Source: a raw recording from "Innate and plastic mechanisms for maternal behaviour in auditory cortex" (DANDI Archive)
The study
Virgin female mice can learn to retrieve isolated pups while co-housed with a mother and litter. The authors imaged calcium in excitatory or inhibitory neurons of auditory cortex while playing pure tones, pup distress calls, or calls morphed to be faster or slower, to ask how much of the cortex's sensitivity to calls is innate and how pup experience and oxytocin shape it.

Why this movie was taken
It is one of many recordings following females through co-housing, with retrieval tested every 12 hours. This virgin had just begun to retrieve. Calls morphed in tempo (changed interval between syllables) were played; the session name includes j3a, listed as a non-prototypical call. Sound times are not stored, so brightening cannot be tied to a sound. In vivo two-photon imaging of a calcium indicator (type not recorded) in excitatory neurons; cells brighten as calcium rises with firing. One grey panel, about 3.9 frames per second, 0 to 59.14 s, an excerpt (raw frames 486-719 of 2020). Three-frame running mean (0.8 s) and slight smoothing blur fast events; fixed contrast; no motion or bleaching correction. No scale; the view may be rotated or mirrored. The excerpt was not chosen for its content and may be uneventful.

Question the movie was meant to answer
Which excitatory neurons, if any, change brightness during playback of tempo-morphed calls, and how do they do so?

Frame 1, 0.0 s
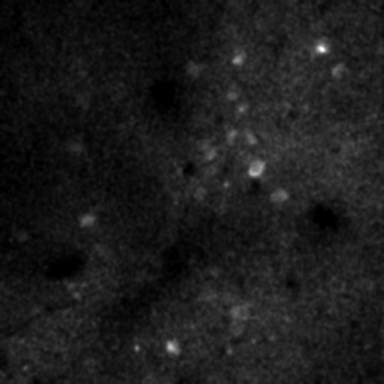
These excitatory neurons of auditory cortex report their firing through a calcium indicator: each spike opens voltage-gated calcium channels, calcium enters the soma and binds the indicator, and fluorescence jumps, then decays over roughly a second as calcium is pumped out. Such neurons receive thalamic and local excitatory input, while inhibitory cells, not seen here, limit how many fire to a given sound. In this virgin, which has just begun retrieving, the experiment asks whether the neurons respond to pup calls whose syllable interval has been changed; in other work, co-housing and oxytocin are linked to changes in cortical tuning to calls.

At this moment most of the population appears quiet. Only one to two dozen somata rise above a dim haze of neuropil, the mesh of dendrites and axons, and many are barely brighter than it. One neuron in the central cluster shows a bright cytoplasmic ring around a dimmer nucleus, as expected when the indicator is kept out of the nucleus. A few compact cells are brighter still, but a single frame cannot separate recent firing from strong expression or chronically high calcium. The dark ovals and the broad dark band are probably blood vessels, which lack indicator and shadow the tissue beneath.

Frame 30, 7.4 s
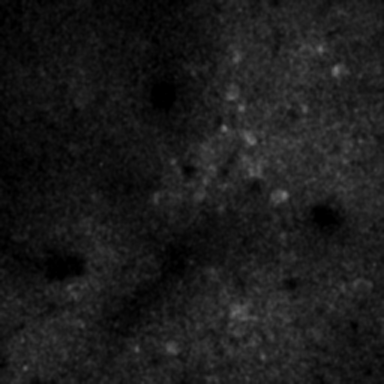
The most active neurons are returning to rest: calcium let in by earlier spikes is being pumped out or taken into stores faster than new spikes replace it. The ringed neuron in the central cluster fades until it barely exceeds the neuropil, and the brightest compact cells lose most of their signal within about 4 s, with time constants near 2 s. This settles the earlier ambiguity: their brightness was largely recent firing, not strong expression. The decline outlasts the one second I gave earlier, so slow indicator, a large calcium load or tapering spikes probably prolong it.

A few cells still fire at the start. The compact soma beyond the dark band and a small profile beside it rise to a peak near 0.8 s, a soma at the lower edge of the central cluster peaks near 1.0 s, and faint profiles beside the dark band and a vessel follow by 1.5 s. These onsets within a second could share an input, perhaps a call, but they are few and most neurons stay quiet. Cells next to the fading ones hold steady and the vessels keep their outlines, which argues against bleaching or a focus shift.

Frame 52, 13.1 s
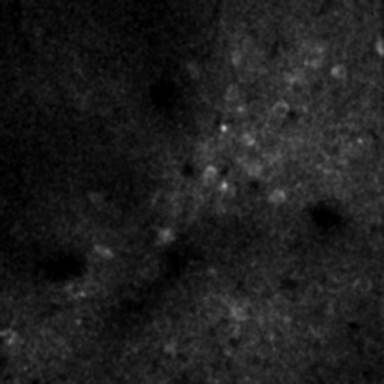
After several seconds of sparse firing, a scattered subset of excitatory neurons becomes active almost together. Between 12.0 and 13.1 s calcium rises in roughly half a dozen or more cells: a ringed neuron in the central cluster, different from the one bright at the start, and its compact neighbour, another compact profile above them, a faint ringed cell farther off, and cells beside the broad dark band and at the field edges. The diffuse neuropil around them brightens by about a tenth at the same moment, as expected if many fine dendrites and axons take in calcium together. Steady neighbours and unchanged vessel outlines make a focus shift an unlikely cause.

Near-coincident onsets in cells so far apart, together with the neuropil rise, suggest shared input, perhaps a call or an internally generated network event; in visual cortex, neuropil signals follow stimuli more reliably than single somata [PMC5519560]. Most neurons stay dim, probably through weak drive or local inhibition. Recruitment is also uneven: a weaker neuropil rise had passed at about 9-11 s, when the compact central neighbour and a small bright profile on the far side flashed, and a neuron beside one vessel starts rising by 11.3 s.

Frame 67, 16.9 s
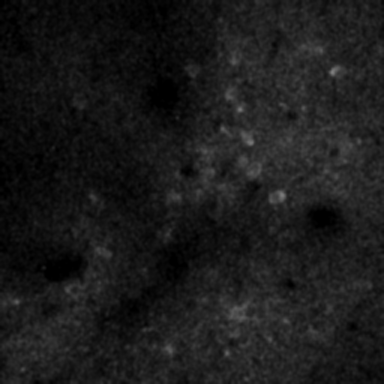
The shared episode of activity is ending, but the recruited neurons do not shut off together. The ringed central neuron is already fading by 13.8 s, while another soma at the edge of that cluster peaks only then and declines over the next 2 s. The faint ringed cell farther off peaks at about 13.6 s and is nearly lost in the neuropil by 15.6 s. A staggered sequence like this could reflect different input delays or spike counts, or local relay after a common drive, though smoothing limits the timing.

One compact profile in the cluster dims to about two-thirds by 14.1 s, brightens again to a second peak at 14.8 s, and then falls sharply, so it probably fired a second burst. Another, on the far side, flares for about 1 s. These profiles are little more than half the width of the ringed somata, so some I called cells may be dendrites cut across. Several somata hold steady, and the vessels and quiet tissue keep their structure, so calcium clearance accounts for the losses. The neuropil returns to its earlier level and no second widespread rise follows.

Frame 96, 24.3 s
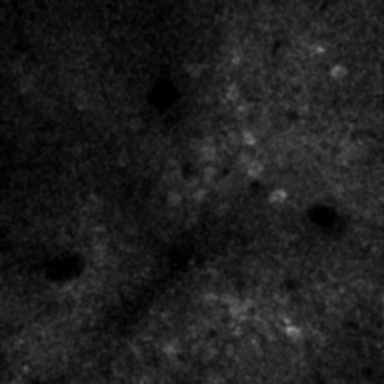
Activity has returned to small, mostly isolated events. A compact profile beside a steady ringed soma on the far side surges from 18.4 s to a peak near 19 s, rises again weakly near 20.7 s, and has lost most of its signal by 24.3 s. At 21.0-21.2 s three structures then peak within about a quarter second: the soma at the edge of the central cluster that had fired last near 13.8 s, the compact soma beyond the dark band, and the small profile beside it. Each fades over about 1-2 s, so these few may share an input.

From 22.5 to 23.6 s, across the broad dark band, calcium lights a thin process more than two somata long with a bright swelling, and by 24.3 s mostly the swelling remains. This is probably a dendrite in the plane, filled by back-propagating spikes or a local dendritic spike; it strengthens my suspicion that some compact profiles are dendrites. The tissue slips sideways by only a fraction of a soma width around 23 s and returns, while its structure stays the same, so movement is unlikely to have revealed the process. Sound times are missing, so none of this can be assigned to a call.

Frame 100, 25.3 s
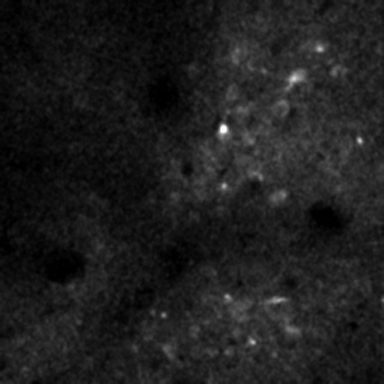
Many scattered neurons and processes probably take in calcium together, in a broader recruitment than the one at 12-13 s. Between 24.6 and 25.3 s the compact profile in the central cluster brightens strongly, and the smaller profile below it, the small far profile, the faint ringed cell and a soma with a probable dendrite rise alongside; beyond the dark band a streak, two puncta and several smaller points light up. The diffuse neuropil brightens by about a tenth at the same moment. Five of the central and far structures had also risen in the earlier episode, which supports a recurring group of co-active cells driven by a shared input, perhaps a call or an internal network event.

A change of depth is a weaker explanation. Steady somata, the large vessels and the fine texture of the inactive tissue keep their places with little lateral slip, and almost nothing is lost as these profiles appear, whereas a new plane should remove cells as it adds others. In this mouse's earlier session, apparently imaged at another depth, the same vessels are present but that texture is largely replaced. A small shift remains possible, since the texture changes slightly here, although active neuropil would do the same.

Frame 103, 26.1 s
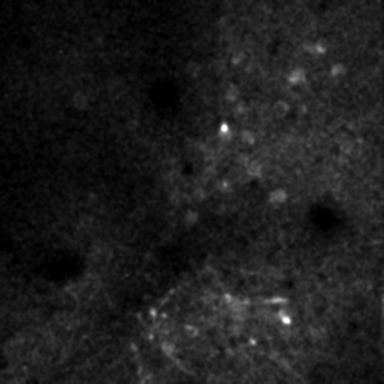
Calcium now spreads through fibres beyond the dark band while the cells recruited at 25.3 s begin to clear theirs. From 25.6 s faint processes emerge there, and by 26.1 s they form a sparse meshwork of thin, partly beaded lines, several running toward the field edge, with the haze between them also brighter. This is probably a local set of dendrites or axons activated together. The streak and its two puncta peak at about 25.6 s and stay in place. A compact profile beside the streak brightens strongly from 25.6 to 26.1 s, while the elongated swelling next to it, lit since 23 s, completes its fade; their timing differs, so they are probably separate structures.

On the opposite side the faint ringed soma dims, the small far profile loses most of its signal within about a second, and the soma with a probable dendrite loses its process before its body, as thin processes clear calcium faster. Vessels, steady somata and inactive tissue keep their structure, so clearance explains these losses better than a plane leaving the cells, although a small shift could add to them. No sound time is available, so this cannot be called a response to a pup call.

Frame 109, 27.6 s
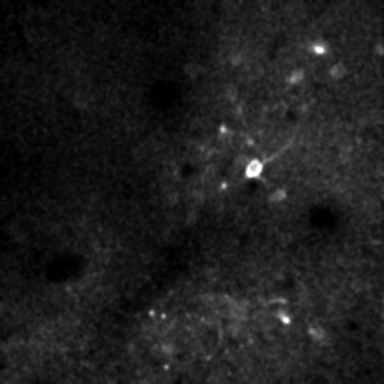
One excitatory neuron in the central cluster, the ringed cell that was bright at the start, probably fires a strong burst, the clearest spiking event so far. Its soma is faint at 26.1 s and a dim disc by 27.1 s, then becomes an intense ring by 27.4 s and brightens further at 27.6 s, faster than its calcium can be cleared. The dimmer nucleus fits indicator largely excluded from it. A long, thin dendrite, a fainter one and a short stub emerge with the ring, probably filled by back-propagating spikes. Neighbouring somata and vessels hold their places, and the surrounding tissue keeps its structure, so a depth shift cannot explain this surge.

A far compact profile brightens at the same time; it had also faded alongside this neuron in the first seconds, so the two may share an input. The neuropil had risen again near 27 s, with a small central profile and a cell at the field edge, but most neurons do not join, so recruitment is sparse.

Beyond the dark band, the meshwork fades gradually, leaving puncta and a dimmer streak, as expected when calcium is cleared from thin fibres, while a soma-like profile appears nearby.

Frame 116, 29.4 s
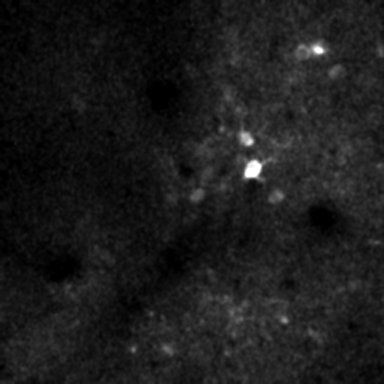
A second small group of cell bodies takes in calcium around the still-loaded central neuron, as the earlier activity in fibres is cleared. Between 28.2 and 28.7 s the central neuron's long dendrite dims, and most puncta and the streak beyond the dark band fade with the haze around them. A neighbouring soma then rises steeply from 28.4 s to a peak at 29.2 s, and a pale ringed neuron beside the far compact profile and a soma at the lower edge of the cluster peak within about a quarter second of it. The central neuron, which had dimmed until 28.7 s, brightens again by 29.4 s in step with them, so it probably fires a second burst; display saturation hides its nuclear hollow.

Four cells rising together suggest a shared input or local excitation, this time without a clear rise of the general neuropil, so the drive is probably more restricted than at 25 s. The tissue slips sideways by a small fraction of a soma width near 29.2 s, but vessels, steady somata and inactive tissue keep their structure, which makes an exchange of depth unlikely. No call can be assigned.

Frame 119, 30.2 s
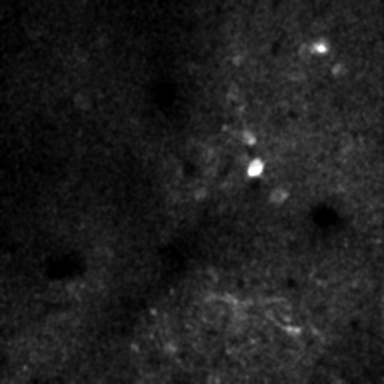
The brief group event is being cleared while fibres beyond the dark band take in calcium again. The pale ringed neuron beside the compact profile fades by 29.7 s and the central neuron's neighbour dims steadily, a decline with a time constant near 1.4 s that fits calcium removal after a short burst. Thin processes emerge at 29.7-30.0 s and by 30.2 s form lines leading to a bright segment. They match the process and swelling that lit up near 23 s more than the beaded meshwork of 26 s, so one dendrite or a small fibre set has probably become active a second time.

The central neuron remains loaded with calcium. Its dendrites fade while the soma stays bright; thin dendrites generally clear calcium faster because of their high surface-to-volume ratio. Somata and vessels slip sideways together by about an eighth of a soma width, but the inactive tissue keeps its structure, so this is lateral movement and not a return to another depth.

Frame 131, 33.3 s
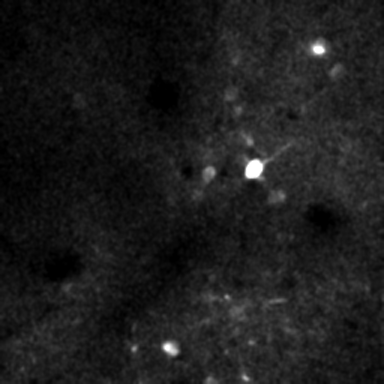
Several neurons fire in succession, and the central neuron among them probably bursts twice more. The swelling beyond the dark band peaks at about 30.7 s, together with a soma at the field edge that had also risen weakly with it near 23 s. Between 31.2 and 31.7 s the central soma brightens sharply and its dendrite reappears, as back-propagating spikes would refill it; the far compact profile surges in step with it, as it did at 27.4 s, and the streak and its two puncta brighten in place by 32 s.

By 33.3 s a soma beyond the dark band, only faintly raised at 32.8 s, becomes intensely bright with the small profile beside it, as they did together at 0.8 and 21 s. The ringed central cell that fired at 13 s rises beside a small vessel, and the central neuron's dendrite re-emerges with short stubs. These near-coincident onsets could reflect shared input, perhaps a call, but most cells stay dim. Vessels, steady somata and inactive tissue keep their places, so firing explains them better than a change of depth. The central soma has stayed bright for about 6 s; its display is saturated, so some rises could be hidden.

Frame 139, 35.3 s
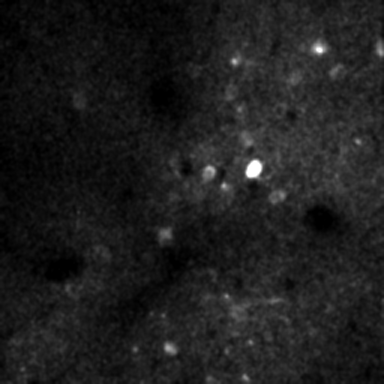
The burst near 33.3 s is winding down, and the scattered group that was active at 13 and 25 s is recruited again. The soma beyond the dark band dims progressively, with a time constant near 2 s, as expected when calcium is cleared after a brief spike train. The central neuron's long dendrite is almost gone by 34.3 s although its soma remains saturated, which fits faster clearance from the thin dendrite.

From about 34.1 s a soma at the field edge brightens, followed by the small central profile and a far compact profile by 34.6-34.8 s, then a soma beside the dark band and the small far profile by 35.1 s; the faint ringed cell also reappears. Most of these were among the cells that rose together in the earlier episodes, and the neuropil again brightens by nearly a tenth. Their return as a set favours a shared drive reaching cells with different delays, although the inputs and any call remain unknown. Large vessels, steady somata and the inactive tissue hold their structure, so depth drift is an unlikely cause.

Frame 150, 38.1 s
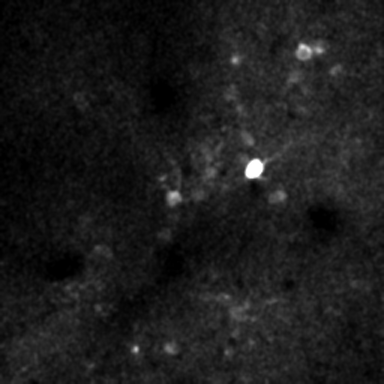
The recruited group reaches its peak, and then the central neuron probably fires another burst. At 35.6-35.8 s the soma beside the dark band, the small far profile, the faint ringed cell, the ringed central cell and two other somata are brightest, with the neuropil about a tenth above its usual level. The central soma instead dims out of saturation by 36.4 s, while the streak and two puncta peak at 36.6 s. It re-intensifies from 36.9 s, and its long dendrite reappears by 37.1 s, is strongest near 37.6 s and fades by 38.1 s while the soma stays bright. That order fits back-propagating spikes loading both compartments, with the thin dendrite clearing first, and favours repeated spiking over slow clearance alone.

Other neurons then light up. The ringed cell beside the far compact profile rises to a clear peak at 38.1 s, the soma at the cluster's edge brightens with a thin, curved process that is probably its dendrite, and a small profile beyond the band brightens with a fine process. These somata had risen earlier in the same places and the tissue keeps its structure, so they are probably firing. Their later onset could reflect local relay or separate inputs; no call can be assigned.

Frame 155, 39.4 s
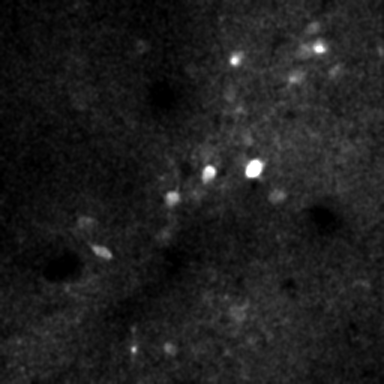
A second neuron in the central cluster, the ringed cell that had risen near 33.5 and 35.8 s, probably fires its strongest burst between 38.9 and 39.4 s. Its soma first shows a pale rim around a dimmer nucleus, then brightens steeply, as calcium influx during a spike train would produce, while the first central soma stays saturated and other neighbours hold nearly steady. It is not alone: the spindle-shaped profile beside a vessel, with its fine process, and the far compact profile peak at about 39.2 s, another far compact profile and the soma with a probable dendrite strengthen by 39.4 s, and the neuropil brightens by nearly a tenth. This suggests another shared input to a sparse, changing subset.

The far ringed cell fades from 38.4 to 38.7 s as its compact partner intensifies. Each has risen without the other before, and inactive tissue and vessels keep their structure, so one is probably clearing calcium while the other fires.

The first central neuron stays saturated as its dendrite fades, so its calcium load persists, but new spikes in it cannot be judged.

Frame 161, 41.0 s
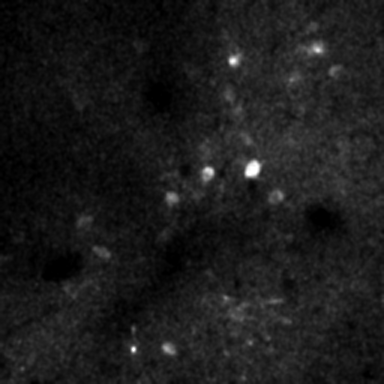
The second central neuron is probably clearing the calcium from its recent burst. Its soma dims gradually after 39.7 s, and by 41.0 s it is again a ring around a darker nucleus, as expected when cytoplasmic calcium falls without strong new firing. The spindle-shaped profile beside the vessel and a weaker profile near it also fade, and the neuropil returns to its usual level. The first central neuron is now clearing too: its saturated area shrinks by about two-thirds over these 1.6 s, so its long calcium load is beginning to fall.

Beyond the dark band, the compact soma and the small profile beside it brighten together from about 40.2 s and peak near 40.5-40.7 s, as they did at 21 and 33.5 s. The pair may belong to one neuron or share an input. The streak and its neighbouring punctum begin to reappear at 40.7-41.0 s, but the beaded meshwork of 26 s does not return.

Somata slip sideways slightly, while vessels and inactive tissue keep their structure, so lateral movement does not account for these changes. No widespread onset suggests a shared call response.

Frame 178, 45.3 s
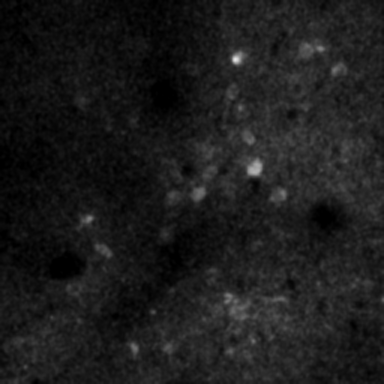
Processes beyond the dark band probably take in calcium together, while the earlier bursts in the central cluster are cleared. Between 41.7 and 42.5 s the streak, its neighbouring punctum and a second punctum with a fine process brighten sharply, then fade until little remains by 44.8 s. They hold their places, rise and fall almost identically, and the meshwork beside them does not brighten, so firing explains this better than drift. They may be branches of one neuron loaded by its spikes, or of several cells sharing an input, but no call can be assigned.

The first central neuron falls out of saturation at about 41.2 s and, despite small rebounds near 42.8 and 44.3 s, is distinctly dimmer by 45.3 s, so calcium removal now outpaces entry. The second fades almost into the neuropil, and the soma beyond the band that rose at 40.2 s also dims.

The soma at the lower edge of the cluster brightens between 43.0 and 45.1 s, and the far ringed cell rises at 41.7 s and again near 44.8 s as its compact partner keeps fading. Somata slip sideways by a fraction of their width, but inactive tissue keeps its structure, so these are probably modest bursts of firing.

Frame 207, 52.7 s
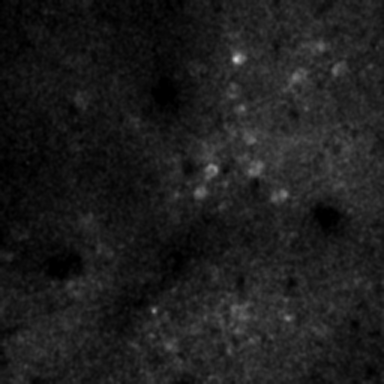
The fibres beyond the dark band probably take in calcium together again, and then a single central neuron fires strongly. By 46.6 s the streak, its neighbouring punctum and the second punctum brighten in place, fade by 47.9 s and are nearly gone by 49.2 s. This repeats the earlier events in the same structures, which strengthens the idea of branches of one neuron or a shared input.

The soma at the lower edge of the central cluster, dim at 46.6 s, is intense by 47.9 s with a faint process, stays bright to about 49.2 s and then dims over about 4 s. Its neighbours do not join, so one or two spike bursts followed by calcium clearance are likely. The first central neuron keeps losing calcium and is again a pale, hollow soma.

Two neuropil rises follow. Near 50 s the elongated swelling beyond the band flares with its thin process, alongside the field-edge soma, the same combination as at 30.7 s. Near 52.2 s the beaded puncta of the 26 s meshwork light up instead, then the ringed central soma and the far soma with a process by 52.7 s. Distinct fibre sets thus seem to be recruited on different occasions. The tissue slips sideways near 48 and 51 s but keeps its structure. Whether calls drove any of this is unknown.

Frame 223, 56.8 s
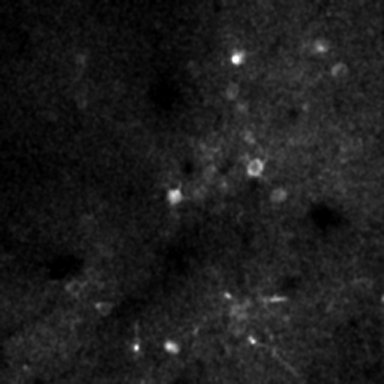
Several excitatory neurons probably fire within about a second by 56.8 s. The soma at the central cluster's edge, beside the dark band, is dim at 56.1 s, then becomes intense with short stubs, and the first central neuron brightens sharply as a ring that keeps its dark nucleus. That fits calcium entering the cytoplasm during spike trains. The streak and two puncta beyond the band, one with a fine process, light up once more, as they have repeatedly since 25 s, while the haze beside them stays steady, again favouring branches of one neuron or a shared input. Most neighbours do not brighten, so recruitment remains sparse; a call is possible but cannot be assigned.

Earlier activity is staggered. The far compact profile fires by about 53.8 s as the far soma with a process finishes clearing its calcium. The small central profile flashes at 55.0 s. The compact soma beyond the band and the punctum beside it rise together from 54.8 to 55.6 s, as on several earlier occasions, alongside another far compact profile.

Vessels, steady somata and inactive tissue keep their structure throughout, so these onsets are better explained by firing than by a change of depth.

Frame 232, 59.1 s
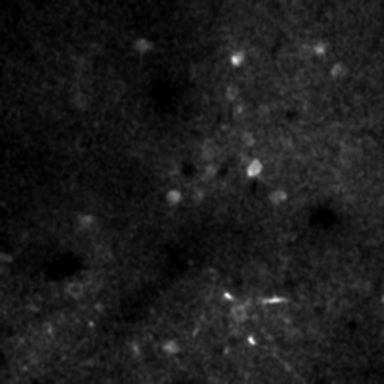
The first central neuron's spike train probably peaks and then ends, so calcium removal overtakes entry. Its ringed soma becomes intense by 57.3 s and a thin dendrite emerges, probably loaded by back-propagating spikes; the dendrite is nearly gone by 58.4 s, while the soma dims to about half its peak by 59.1 s. The soma at the cluster's edge had peaked about 0.7 s earlier and was already fading by 57.3 s, which weakens the case for one shared drive, though a common input with different delays would look similar.

Beyond the dark band, the streak and both puncta dim together around 58.4 s and recover by 58.9 s in place, again suggesting branches of one neuron or a common input. Between 57.9 and 58.4 s a profile beside the band fades as a faint soma emerges near a vessel, probably separate clearance and firing, since the tissue around them keeps its structure.

Overall, firing in this excerpt looks sparse, with staggered single-cell bursts and several near-coincident episodes in recurring groups. Without sound times, none of it can be called a response to tempo-morphed calls.

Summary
Excitatory neurons of auditory cortex receive thalamic and local input, while inhibition limits how many fire. Spikes admit calcium, which brightens the indicator until it is cleared. Here firing looked sparse, with staggered single-cell bursts and several near-coincident episodes. At 0 s a ringed central neuron and a few compact profiles were bright; they faded by 7 s. Scattered profiles rose nearly together at 12-13 s, again at 25-27 s and at 34-36 s, with partly the same members each time and the surrounding neuropil about a tenth brighter. The central neuron brightened strongly at 27.4 s and stayed bright for about 18 s, saturated or nearly so until 41 s, with its dendrite reappearing near 31.7, 33 and 37 s, probably from repeated bursts. A neighbouring ringed cell fired near 33, 36 and, most strongly, 39 s. The central neuron faded by 52.7 s, then brightened again near 57 s. Beyond the dark band, a streak and two puncta brightened together at about 25.6, 32, 36.6, 42.5, 46.6 and 57 s, probably as branches of one neuron or through shared input. The tissue slipped sideways slightly, but its inactive parts kept their structure, so depth drift was at most small.

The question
The movie answers this partly. It shows which neurons changed brightness, but not whether calls drove them. The clearest is the central ringed neuron: bright at 0 s, almost absent at 25.3 s, near saturation from 27.6 to 41.0 s, and active again at 57 s. The second central cell (39.7 s), a lower-edge soma (47.9 s), an edge soma (13.8, 21, 38-40 and 56.6 s) and a soma beyond the dark band (0.8, 33.5, 40.7 and 55.6 s) gave separate rises, each jumping within about a second and decaying over roughly 2-3 s. Most cells stayed dim, in line with the sparse sound responses recorded in awake rat auditory cortex [PMC2214813]. The near-coincident episodes could reflect calls, spontaneous network events or changes of arousal. Without sound times, neither call responses nor tempo preference can be judged.

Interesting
1. The central neuron held high calcium for well over 14 s. This could mean recurrent bursting, slow clearance or unusual indicator load. Its repeated re-brightening with the dendrite, and its decay of about 2 s at the start, favour bursting. I am fairly sure of the elevation, less so of its cause, because saturation hides new spikes. Unsaturated imaging with cell-attached recording would test it.

2. The streak and two puncta brightened together in place six times, while the haze beside them usually stayed steady, and they stayed co-active in another recording of the same plane. They may be branches of one neuron, or inputs sharing a drive. I am confident they are co-active, but unsure they are connected. Fast volumetric imaging, with tracing of the branches, would decide.

3. A scattered group of cells and processes rose together near 13, 25 and 35 s, each time with the neuropil. Recurring ensembles occur in visual cortex both spontaneously and with stimuli [PMC8376248], so this could be call-driven, internally generated or tied to arousal. I am fairly sure of the recurrence here, but it was weaker in another recording of the same plane. Aligning the episodes to sound times, with locomotion and pupil size recorded, would separate these possibilities.

